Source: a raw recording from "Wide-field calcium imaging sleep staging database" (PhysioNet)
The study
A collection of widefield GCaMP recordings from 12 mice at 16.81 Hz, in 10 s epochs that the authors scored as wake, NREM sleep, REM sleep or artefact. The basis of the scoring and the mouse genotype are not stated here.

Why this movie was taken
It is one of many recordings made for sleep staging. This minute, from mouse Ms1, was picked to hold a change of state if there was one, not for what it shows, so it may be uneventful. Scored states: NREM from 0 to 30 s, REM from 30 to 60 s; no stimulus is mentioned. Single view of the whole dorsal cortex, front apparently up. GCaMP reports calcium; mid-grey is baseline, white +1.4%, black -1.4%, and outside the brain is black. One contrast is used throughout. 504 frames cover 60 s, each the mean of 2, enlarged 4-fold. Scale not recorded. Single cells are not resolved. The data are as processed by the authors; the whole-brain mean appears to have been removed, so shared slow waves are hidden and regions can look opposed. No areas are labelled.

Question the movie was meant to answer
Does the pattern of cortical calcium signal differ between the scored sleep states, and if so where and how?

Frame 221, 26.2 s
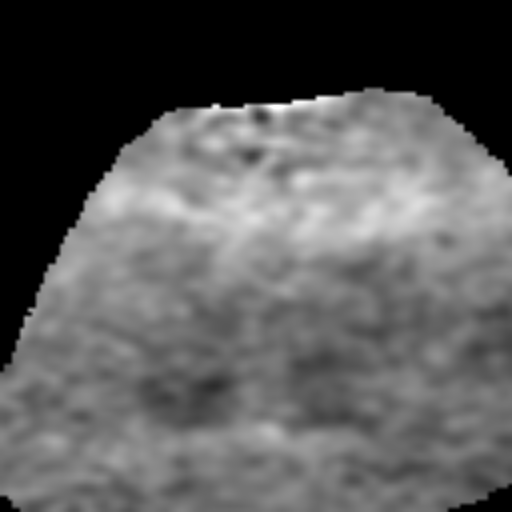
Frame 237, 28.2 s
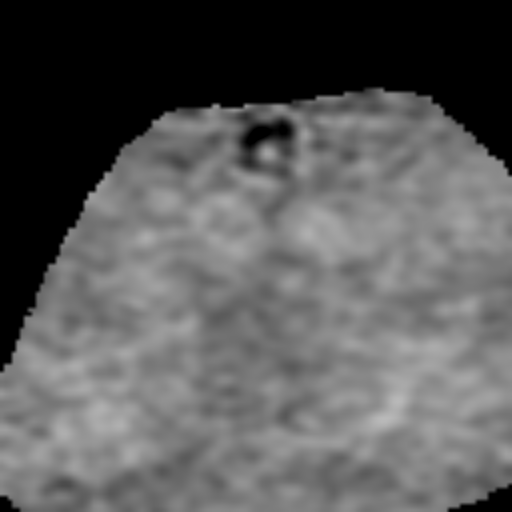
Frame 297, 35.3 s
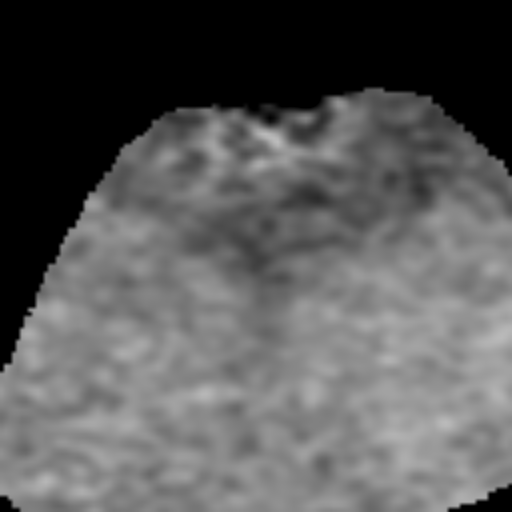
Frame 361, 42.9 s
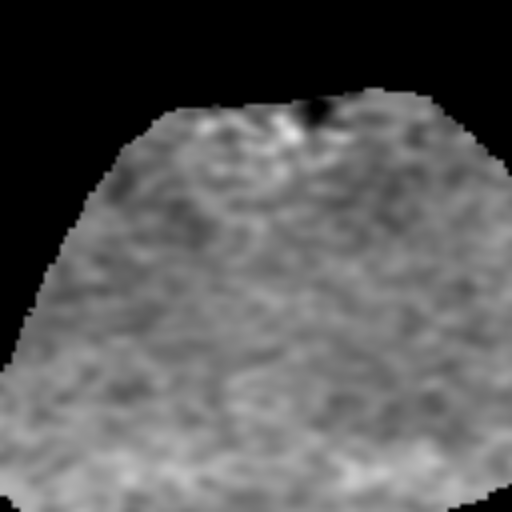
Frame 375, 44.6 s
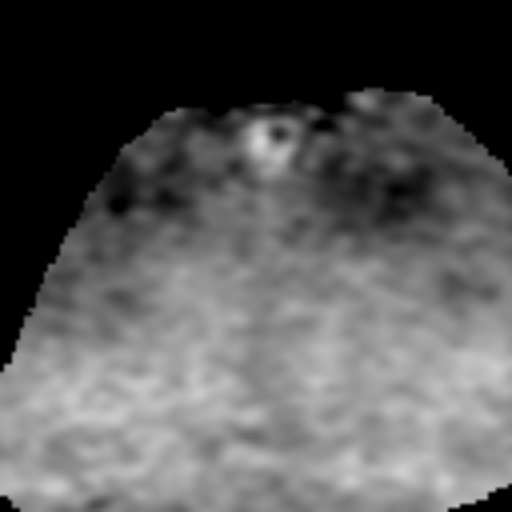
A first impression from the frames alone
The strongest NREM map and the strongest REM map look like sign-inverted copies of one front-to-back pattern. Seen: at 25.6-27.3 s (NREM) a bilateral frontal high has a transverse rear border, with paired low patches beside the posterior midline. At 49.5, 53.0 and 58.7 s (REM) a frontal low has its rear border at nearly the same place, and at 58.7 s posterior medial patches near the former lows are high. Known (PMC9653484): in other mice retrosplenial cortex is least active in NREM, and REM suppresses motor and engages retrosplenial and visual cortex. Inference: sleep state may set the sign and dwell time of one fixed cortical axis rather than recruit different networks. Mean removal favours opposed maps, but it does not dictate the same borders.

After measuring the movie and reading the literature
One front-to-back brain pattern flips sign during sleep
In this minute of mouse sleep, one brief front-bright, back-dark calcium pattern in non-REM sleep is close to a negative image of the later REM pattern, but such inverted pairs are expected from the way the data vary and are processed, occur within single states too, and match a 2022 report.

Four decisive tests could not be run: restoring the global mean, examining haemoglobin, registering to an atlas, and using full-length runs. One that could be run came out against any special meaning: surrogates with this movie's spatial covariance but random timing give equally inverted pairs (median -0.95, observed -0.91). Mean removal, baseline centring and choosing the window after viewing could therefore produce much of the opposition.

What is seen: the first reader noticed a frontal-high, rear-low calcium pattern late in NREM and its apparent negative in REM. For that one NREM excursion the resemblance is real. It correlates at -0.94 with the REM map and at -0.91 or below with 3 of 3 named REM windows, nearly as closely as those windows agree with one another. Even the rear alone is inverted (-0.76), with paired posteromedial patches that mean removal would not dictate. The border agrees in 4 of 6 strips and fails at far left. But the window is not the strongest NREM map: that is a midline- and sinus-shaped event at 8-10 s, and the strongest NREM and REM windows correlate at only -0.43.

The best reading is one bipolar front-to-rear axis visited with both signs. Late NREM, centred on its own mean, shares REM's leading axis (0.97). Across five movies from four mice, 26 of 35 NREM-REM epoch pairs share a leading pattern above the level of smooth random maps. The exceptions include most pairs from this movie's first 20 s, and Ms3's wake pattern differs from its sleep pattern. Much of the axis is a plain gradient. It also leads in one all-wake movie, except at 2-4 Hz.

So "one axis rather than different networks" is mostly supported, while "state sets the sign" is not. REM is mostly frontal-low in 4 of 5 movies, but the fifth, from the same mouse, swings both ways. NREM in Ms2 and Ms3 is already frontal-low, and in 4 of 4 other movies the strongest NREM map has the same sign as the strongest REM map. State biases dwell time at most.

The cause is untested. A neural origin is inferred from the axis persisting at 1-4 Hz in this movie; most of its variation is slow enough for blood volume to contribute. Area names are inferred.

The idea is in print. PMC9653484, opened in checks, reported that NREM oscillates between a REM-like pattern (medial/occipital high, sensorimotor low) and its opponent, with ratios of 23:1 in REM, 1:1.1 in NREM and 1:3.2 in wake. Nothing established here is new. The one loose end is REM visiting both signs in Ms1_fc12, a single movie that baseline centring could explain.

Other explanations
1. Mean removal plus one dominant mode, with the window chosen after viewing. FOR: mean near zero; in 300 surrogates the most opposed pair had median r -0.95, observed -0.91; epoch PC1s are largely a pure front-rear gradient (|cos| 0.47-0.77 in main). AGAINST as a full account: medial patches and reproducible rear-only structure. It explains why an inverted copy exists, not its whole shape. About 0.65 as a contributor.
2. Baseline centring over the run or excerpt: would force opposite state means. FOR: mainly-REM Ms1_fc12 swings about zero. AGAINST: within-state centred PC1s still agree. About 0.4 as a contributor to the signs.
3. Blood-volume or haemoglobin residue, which rises in sleep (PMC7758068 abstract). FOR: correction unknown; midline/sinus-shaped event at 8-19 s; most power on the axis is below 0.3 Hz. AGAINST: in the main movie the axis also leads at 1-4 Hz, faster than typical haemodynamics (inference). About 0.2 as the main cause.
4. Movement or window motion. FOR: grainy frontal texture. AGAINST: bilateral, sustained, similar in other mice. About 0.05.
5. Separate NREM and REM networks. FOR: 9 of 35 NREM-REM epoch pairs fall below the chance limit, mostly early NREM of the main movie and one Ms6 epoch. AGAINST: 26 of 35 above it. About 0.1.

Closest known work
PMC9653484 (Nat Commun 2022), opened, passages read; figures not viewed. SAME: cortex-wide GCaMP in sleeping head-fixed mice with global signal regression. NREM "frequently exhibited a high positive or negative correlation with the PC1REM in a transient manner", oscillating between a REM-like state (medial/occipital high, somatic sensorimotor low) and a REM-opponent state with the opposite pattern. REM-like to opponent ratios: REM 23:1, Wake 1:3.2, NREM 1:1.1 (15 recordings, 5 mice, EEG). Captions of Fig. 5c and Fig. 8 suggest both maps are shown. DIFFERS: other mice and laboratory; here the strongest frontal band is anterior; Ms1_fc12 REM visits both signs far more than 23:1, baseline unknown. LEFT AS NEW: nothing established; only that unexplained REM movie.
PMC7758068 (eLife 2020), not opened, abstract only: large blood-volume increases in NREM and REM; relevant to rival 3; no calcium axis.
PMC5648115 (PLoS One 2017), not opened, abstract opening only: calcium functional connectivity in anaesthetised and awake mice.

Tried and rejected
Strongest-frame ranking did not select the claimed NREM window. Two-zone step as whole explanation: rejected, rear-only structure is reproducible. Baseline centring as whole explanation: rejected by within-state PCA. State fixes sign: rejected by Ms1_fc12 and by NREM in Ms2 and Ms3. Phase-randomised null: inversion no stronger than expected given the dominant axis. An earlier statement that the axis was shared in 5 of 5 movies was replaced by epoch-pair counts against a random-map null (26 of 35), because whole-NREM agreement in the main movie is only 0.61, inside the null's range. The REM-mean axis in Ms1_fc12 was poor (0.47 with its PC1), so the main movie's axis was used for that mouse. Not testable: with vs without global mean, haemoglobin, atlas registration, full runs.

